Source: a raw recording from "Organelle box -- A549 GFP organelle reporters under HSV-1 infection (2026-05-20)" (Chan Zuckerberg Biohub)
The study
Live A549 human lung adenocarcinoma cells, each well carrying one of eight GFP-tagged organelle markers, were left uninfected or infected with mCherry-tagged herpes simplex virus 1 (HSV-1) at MOI 3 and imaged by spinning-disk confocal every 3 h. The collection pairs organelle reporters with label-free, DNA and virus channels.

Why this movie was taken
It is one of 16 infected fields (well C2) with the MAP4 marker; 9 uninfected fields (well D2) are the control. It was not chosen for what it shows. Top left: GFP-MAP4 (microtubules), a maximum projection that may not span the whole cell depth. Top right: label-free phase, one plane. Bottom left: the virus's mCherry, which fills infected cells, one plane. Bottom right: Hoechst (DNA), one plane. There are 8 frames, at 0, 3, 6, 9, 12, 15, 18 and 21 h after virus was added; 0.349 µm per pixel. Contrast is fixed, with gamma 0.7 for fluorescence; the brightest parts can saturate. Bleaching, drift and focus are uncorrected. Cells can move, divide or detach unseen between frames. Fields of one well may overlap and are not independent replicates.

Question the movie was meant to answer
Over 21 h after virus is added, do the microtubule marker, cell shape, nuclei and viral mCherry signal change, and if so when and in which cells?

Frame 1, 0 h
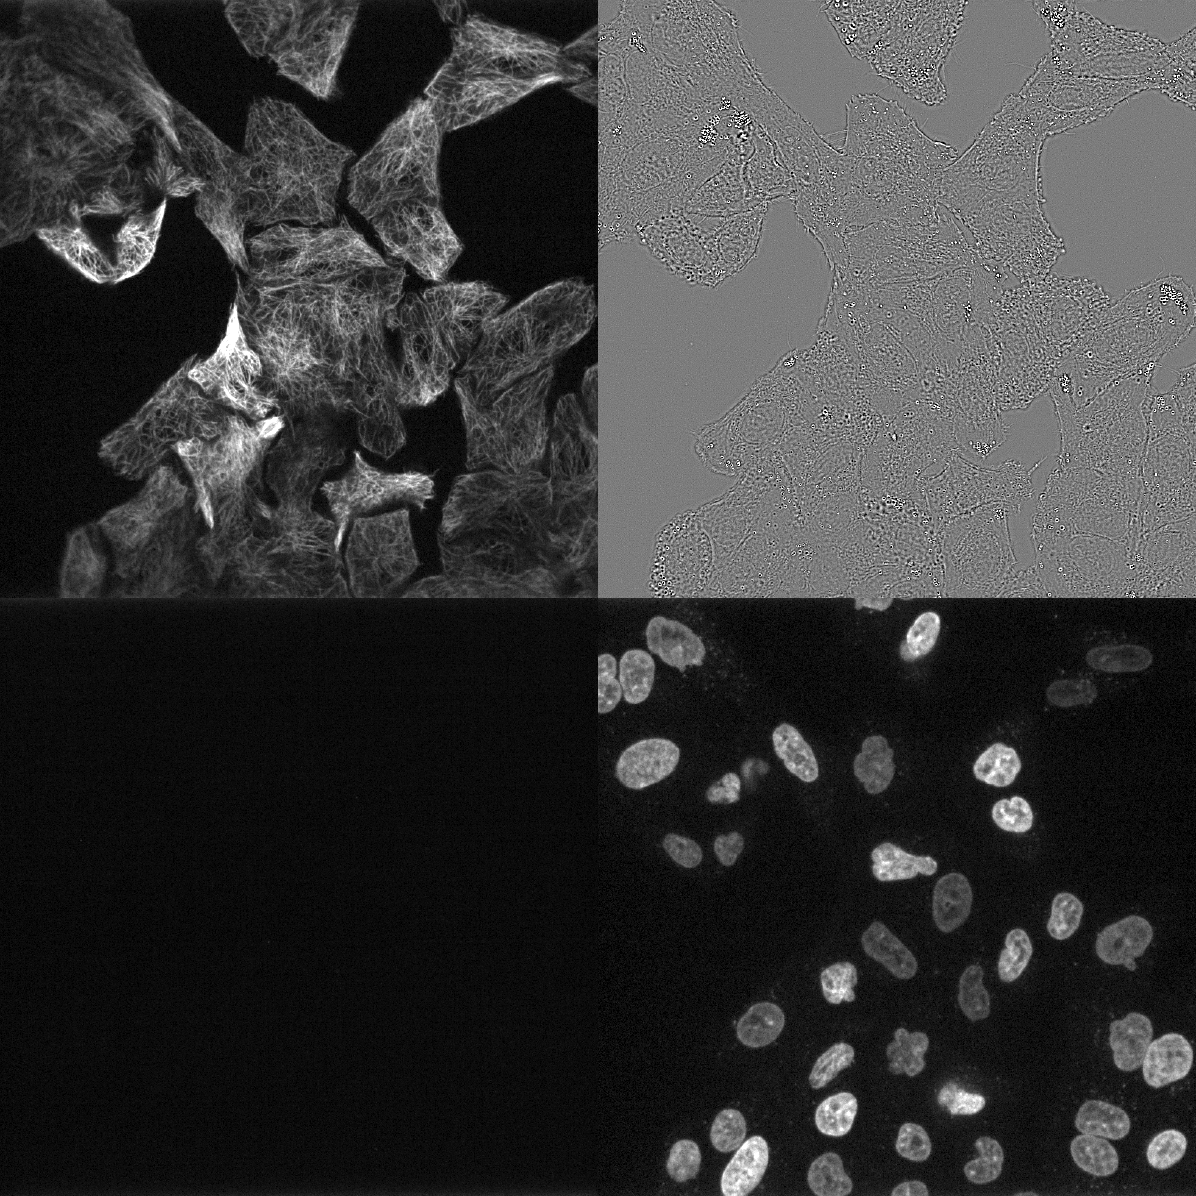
These A549 lung carcinoma cells are still in their pre-expression state, spread flat in cohesive islands with bare gaps between them. Their interphase microtubules stiffen the cytoplasm and serve as tracks for motor-driven cargo. GFP-MAP4 binds along the microtubule lattice, so it reports both the polymer and how much marker each cell carries. Most cells show a dense mesh of long, curving filaments reaching the margins, without one dominant focus. A few narrow or angular cells are much brighter, probably through higher expression or greater thickness rather than more microtubules.

HSV-1 is known from other work to fuse with the cell, ride dynein along microtubules to the nucleus and release its DNA through nuclear pores. Viral transcription, replication and capsid assembly follow there, and late infection commonly rearranges microtubules, displaces host chromatin and rounds cells. The experiment asks when each of these shows up, and in which cells.

At 0 h no cell has detectable mCherry, as expected before viral genes have been expressed; this cannot tell us which cells have taken up virus. Hoechst shows interphase nuclei with textured chromatin and dark, probably nucleolar, gaps. Several nuclei are already lobed or indented, so irregular nuclear shape alone cannot later be credited to infection.

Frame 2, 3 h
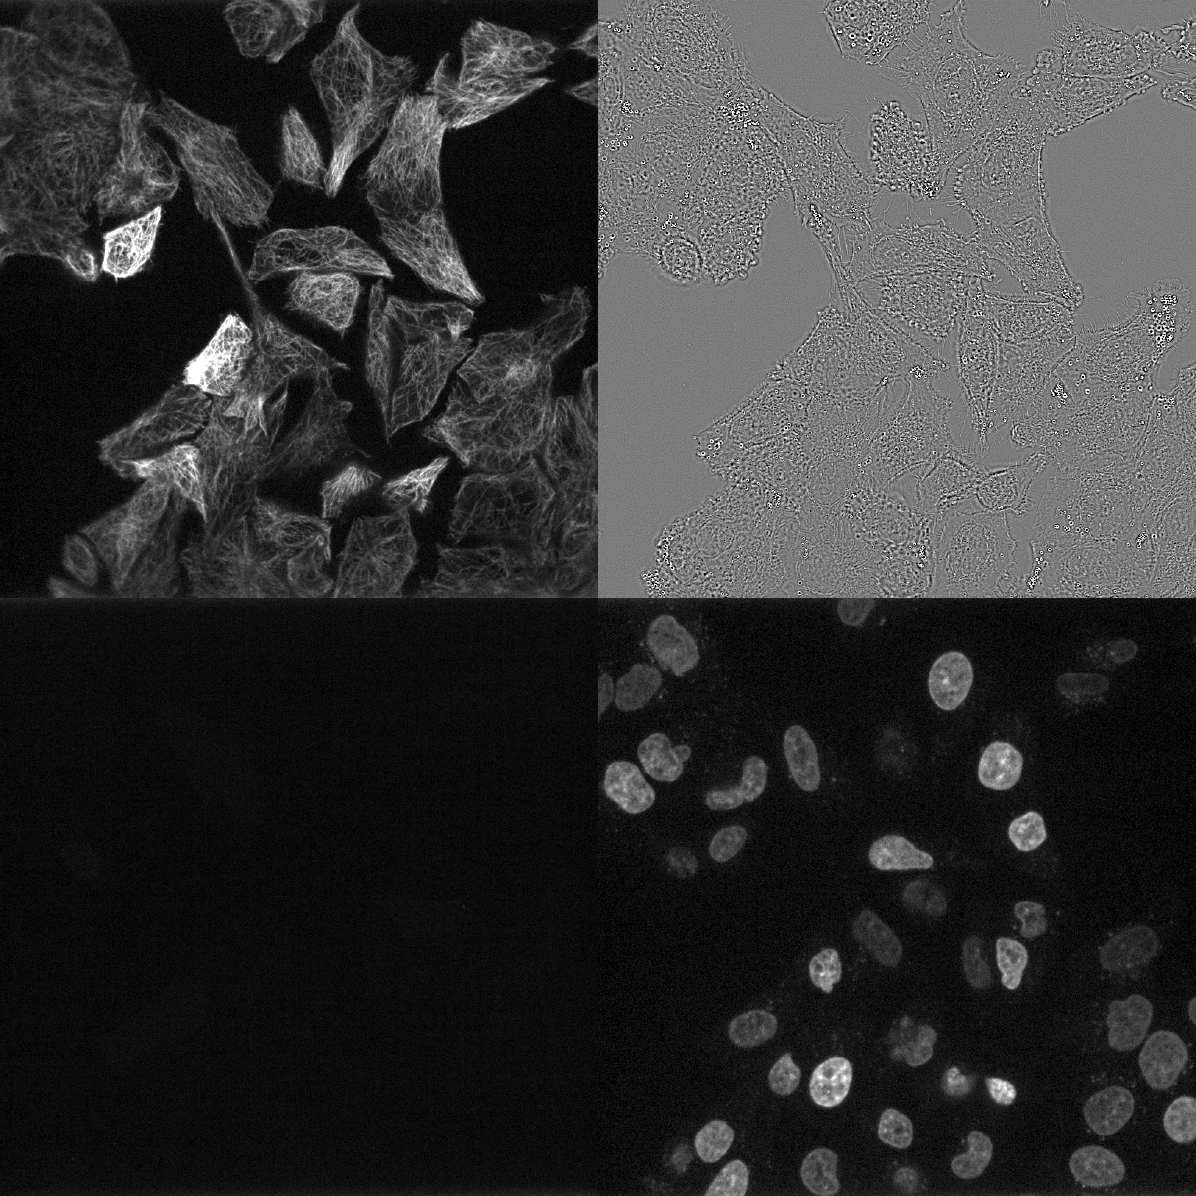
Viral gene expression is just starting, while the cells mainly crawl and reshape. mCherry is faintly above background in at least four cells: most clearly a small, rounded one at the edge of the upper-left island and a spread one in the lower-left group, and more weakly an elongated cell beside the island and a small cell near the centre. This does not mean the other cells escaped virus.

The interphase microtubule network persists, with separate MAP4-decorated filaments still reaching the margins and no general collapse or bundling. In elongating cells they now run mostly along the long axis, and one cell trails a thin, microtubule-filled process. Several neighbours have pulled apart in MAP4, but phase shows cell material in some of these gaps, probably from cells with little marker.

The bright angular cell low in the field, whose nucleus already looked double at 0 h, has resolved into two small bright cells that still touch, each with one small nucleus. Daughters of a division finished by 0 h, or two overlapping cells, would both fit. Nuclei lack obvious chromatin displacement. Uninfected A549 sheets stay joined and begin to fill their gaps over the same hours, so the pulling apart may already be a response to the inoculum.

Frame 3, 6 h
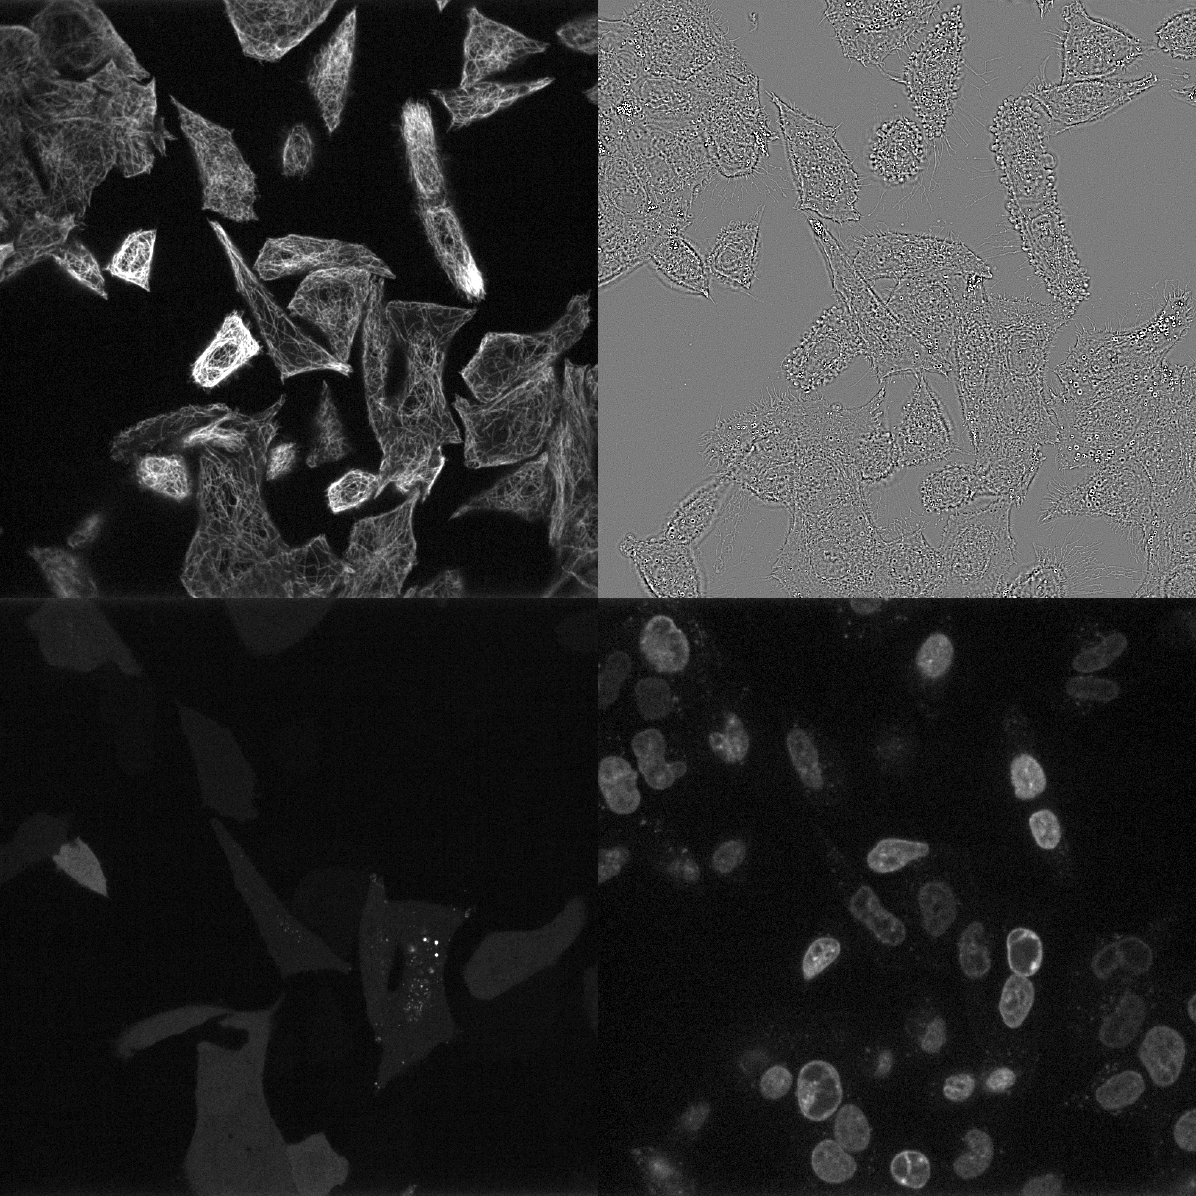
The infection has moved clearly into viral gene expression, unevenly from cell to cell, and the sheet has broken up. mCherry fills about a dozen cells clearly and several more faintly, brightest in the small cell at the edge of the upper-left island, one of those already positive at 3 h. Entry time, genomes received and cell state could all explain the spread.

Viral DNA replication is probably under way in at least three mCherry-positive nuclei. In the central cell and two lower-left cells, Hoechst has shifted from textured chromatin to a bright rim around a dark interior, as when HSV-1 replication compartments push host chromatin outward. Hoechst overall is about half as bright as at 0 h, even in nuclei of mCherry-negative cells, so the rim pattern rather than dimming marks infection.

Two central neighbours now share even, continuous mCherry and MAP4 around a slot-like gap, with three nuclei, where at 3 h only one small part was positive. Viral fusion is possible, but overlap is not excluded. The bright mCherry puncta there are unidentified.

Microtubules remain filamentous in positive cells, so chromatin changes precede any network collapse. Many cells have narrowed or retracted, leaving retraction fibres: MAP4-covered area has dropped from 67% to 55% in 3 h. The right-hand pair has halved its footprint, from about 1,950 to 960 µm², without detectable mCherry, so retraction does not mark expression. Uninfected sheets stay spread at this time, so it probably reflects exposure to the inoculum or signals from infected neighbours.

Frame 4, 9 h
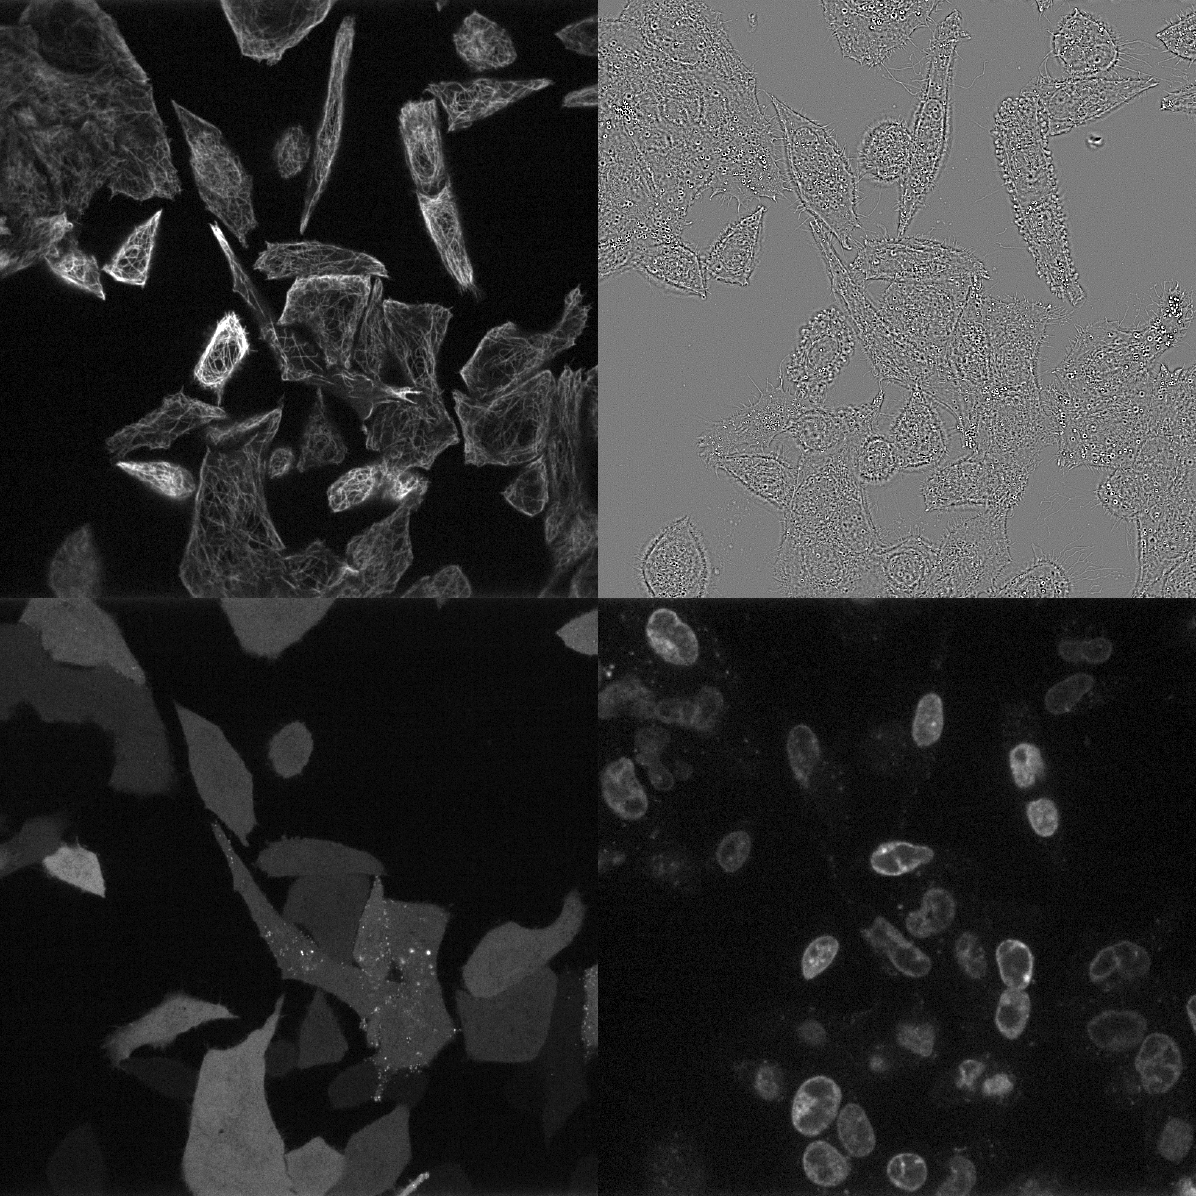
Viral gene expression has spread to most of the field and intensified. mCherry now fills more than twenty cells, and the large lower-left cell has brightened strongly. That pace fits many cells infected by the inoculum reaching expression at different times; in another mCherry HSV-1 system, onset varied by more than 3 h between cells [PMC5671993]. Early cell-to-cell spread could contribute. The right-hand pair, the upper spindle cell, two MAP4-bright angular cells and two upper-right neighbours remain undetectable.

Chromatin displacement, probably from growing replication compartments, has reached more positive nuclei: Hoechst rims and dark interiors now appear in the elongated nucleus above the centre and more clearly in the right-hand group.

The central neighbours look joined but are not clearly one syncytium. The elongated cell to the left reaches across the group with mCherry close to theirs, yet the bright MAP4 bundle at its tip lies across the right-hand body's own filaments, as in overlap. The left-hand strip is about a quarter brighter in mCherry than that body, where the two had matched at 6 h. The body itself is even in mCherry and holds two nuclei, so fusion there remains possible.

The reaching arm has only sparse, crossing filaments, suggesting local microtubule rearrangement or stretching. Other positive cells keep networks reaching their margins, so expression and chromatin displacement still precede any general collapse.

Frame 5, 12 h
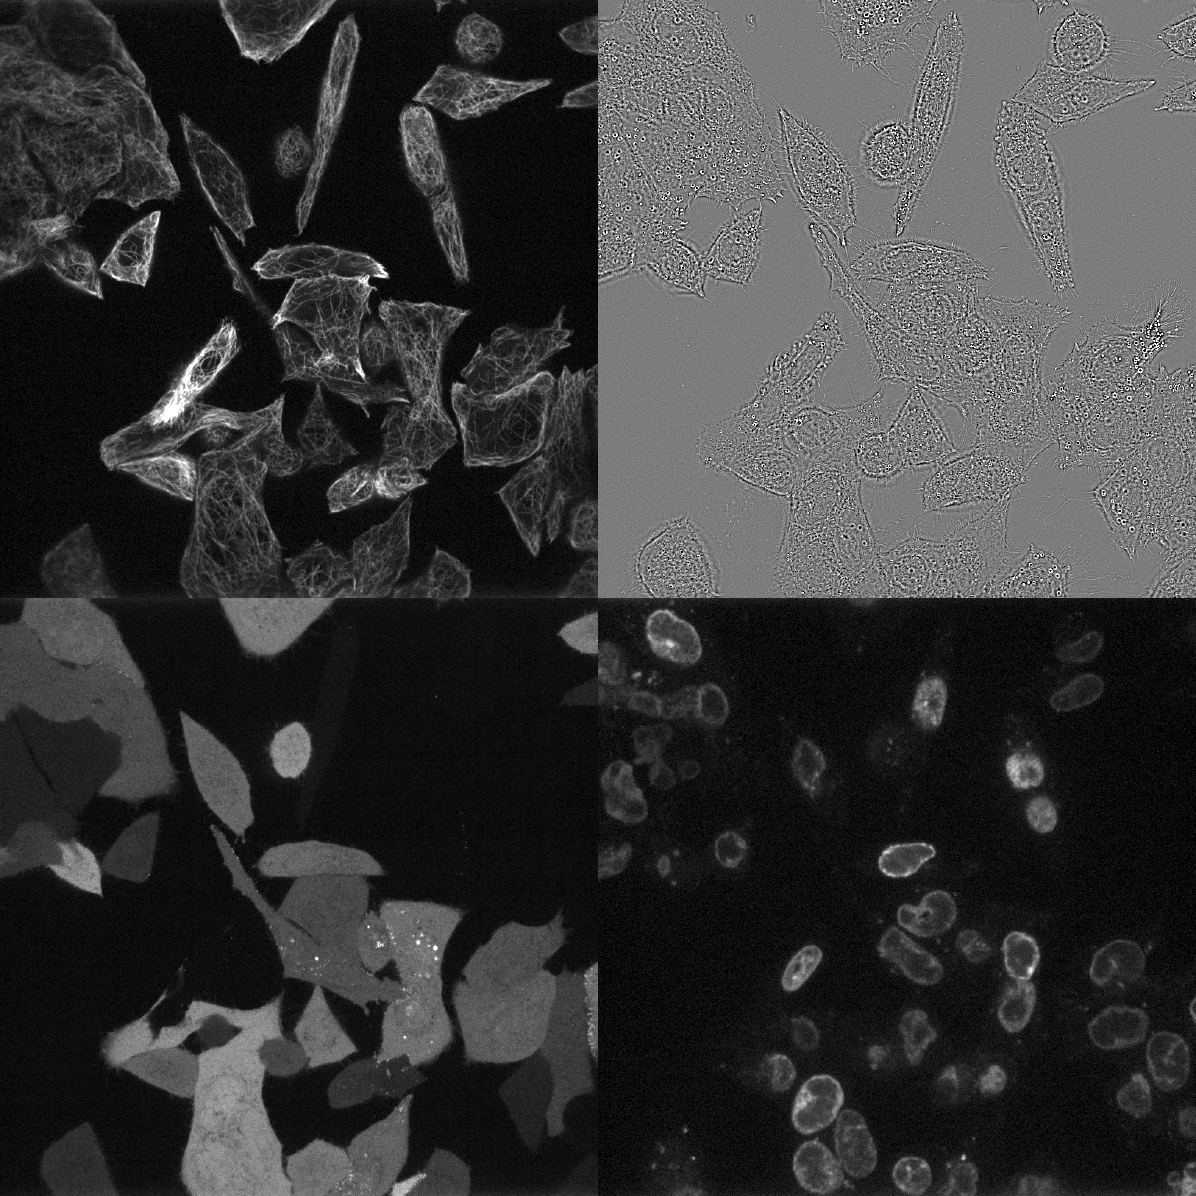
Viral gene expression is intensifying in most infected cells and reaching late starters. The small round cell beside the upper spindle has jumped more than threefold to among the brightest in mCherry. The left angular cell is now clearly positive, the spindle barely so, and the two upper-right neighbours only just above background. The right-hand pair remains undetectable. Delayed expression or secondary spread could both explain these latecomers.

Chromatin displacement has spread and sharpened: Hoechst rims around dark interiors now mark both left-central nuclei and several right-hand ones, consistent with expanding replication compartments.

Microtubules have not collapsed. Positive cells keep long filaments, though one right-hand cell now has a stronger peripheral band, suggesting local reorganization. The MAP4-brightest cell has elongated into the lower-left group with at most a trace of mCherry; this probably reflects ordinary migration.

The central cells are now separable: the elongated cell, a small rounded cell that was the left-hand strip, and the right-hand body have distinct edges, and the body is nearly twice as bright in mCherry as the elongated cell. A shared cytoplasm would even this out, so overlap is favoured. The right-hand body still holds two nuclei, so fusion there remains possible.

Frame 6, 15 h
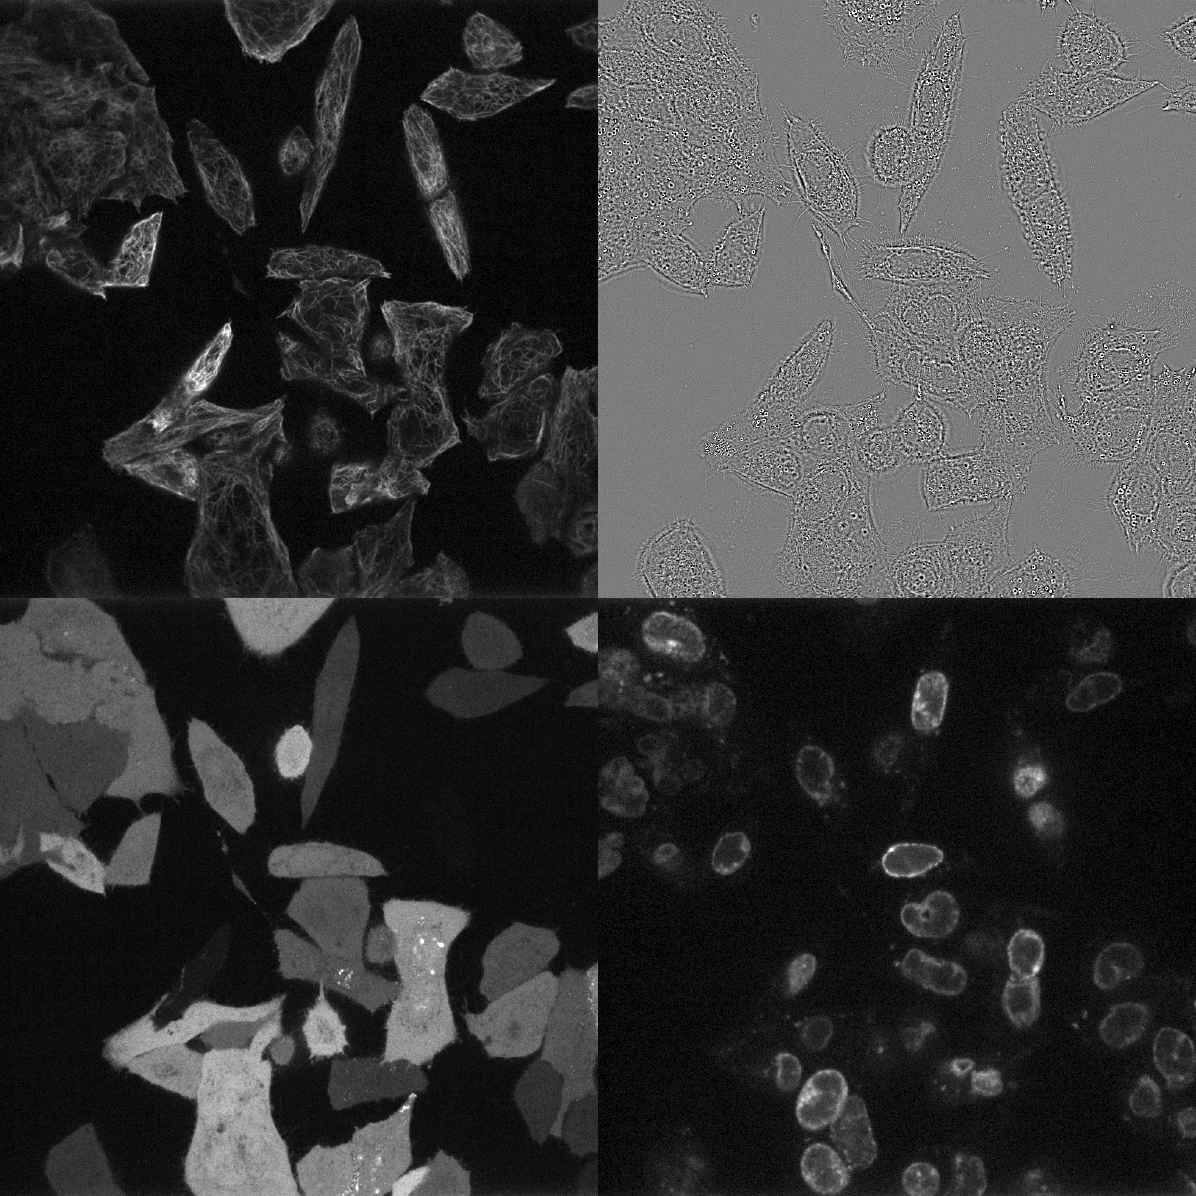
Viral expression has now reached nearly all the late starters. The upper spindle is clearly mCherry-positive, the rounded upper-right cell and its pointed neighbour have risen from a trace to clear signal, and the MAP4-brightest cell is faintly positive. In the right-hand pair the lower cell shows a first trace just above background, while the upper remains undetectable. The spindle's chromatin has moved from textured to rimmed with bright patches, so its nucleus is probably remodelling soon after expression became visible.

Some positive cells are losing more spread area. The small triangular central cell has contracted from about 370 to 255 µm² into a spiky body, with brighter mCherry and no resolvable long MAP4 filaments, though rounding out of focus could hide them. A small cell at the right edge of the field has also gone from clear filaments to a dim, diffuse MAP4 haze, so local network loss is possible there too. The right-hand cells have pulled in, and their microtubules curve more around the cell. Weakened adhesion plus actomyosin contraction could explain this. Uninfected sheets stay flat at the same time, which ties the contraction to the infected well. Most other positive cells keep filaments.

The elongated central cell has withdrawn its long arm, leaving a thin beaded strand, and its body stays distinct from its neighbours. This further favours overlap over fusion there.

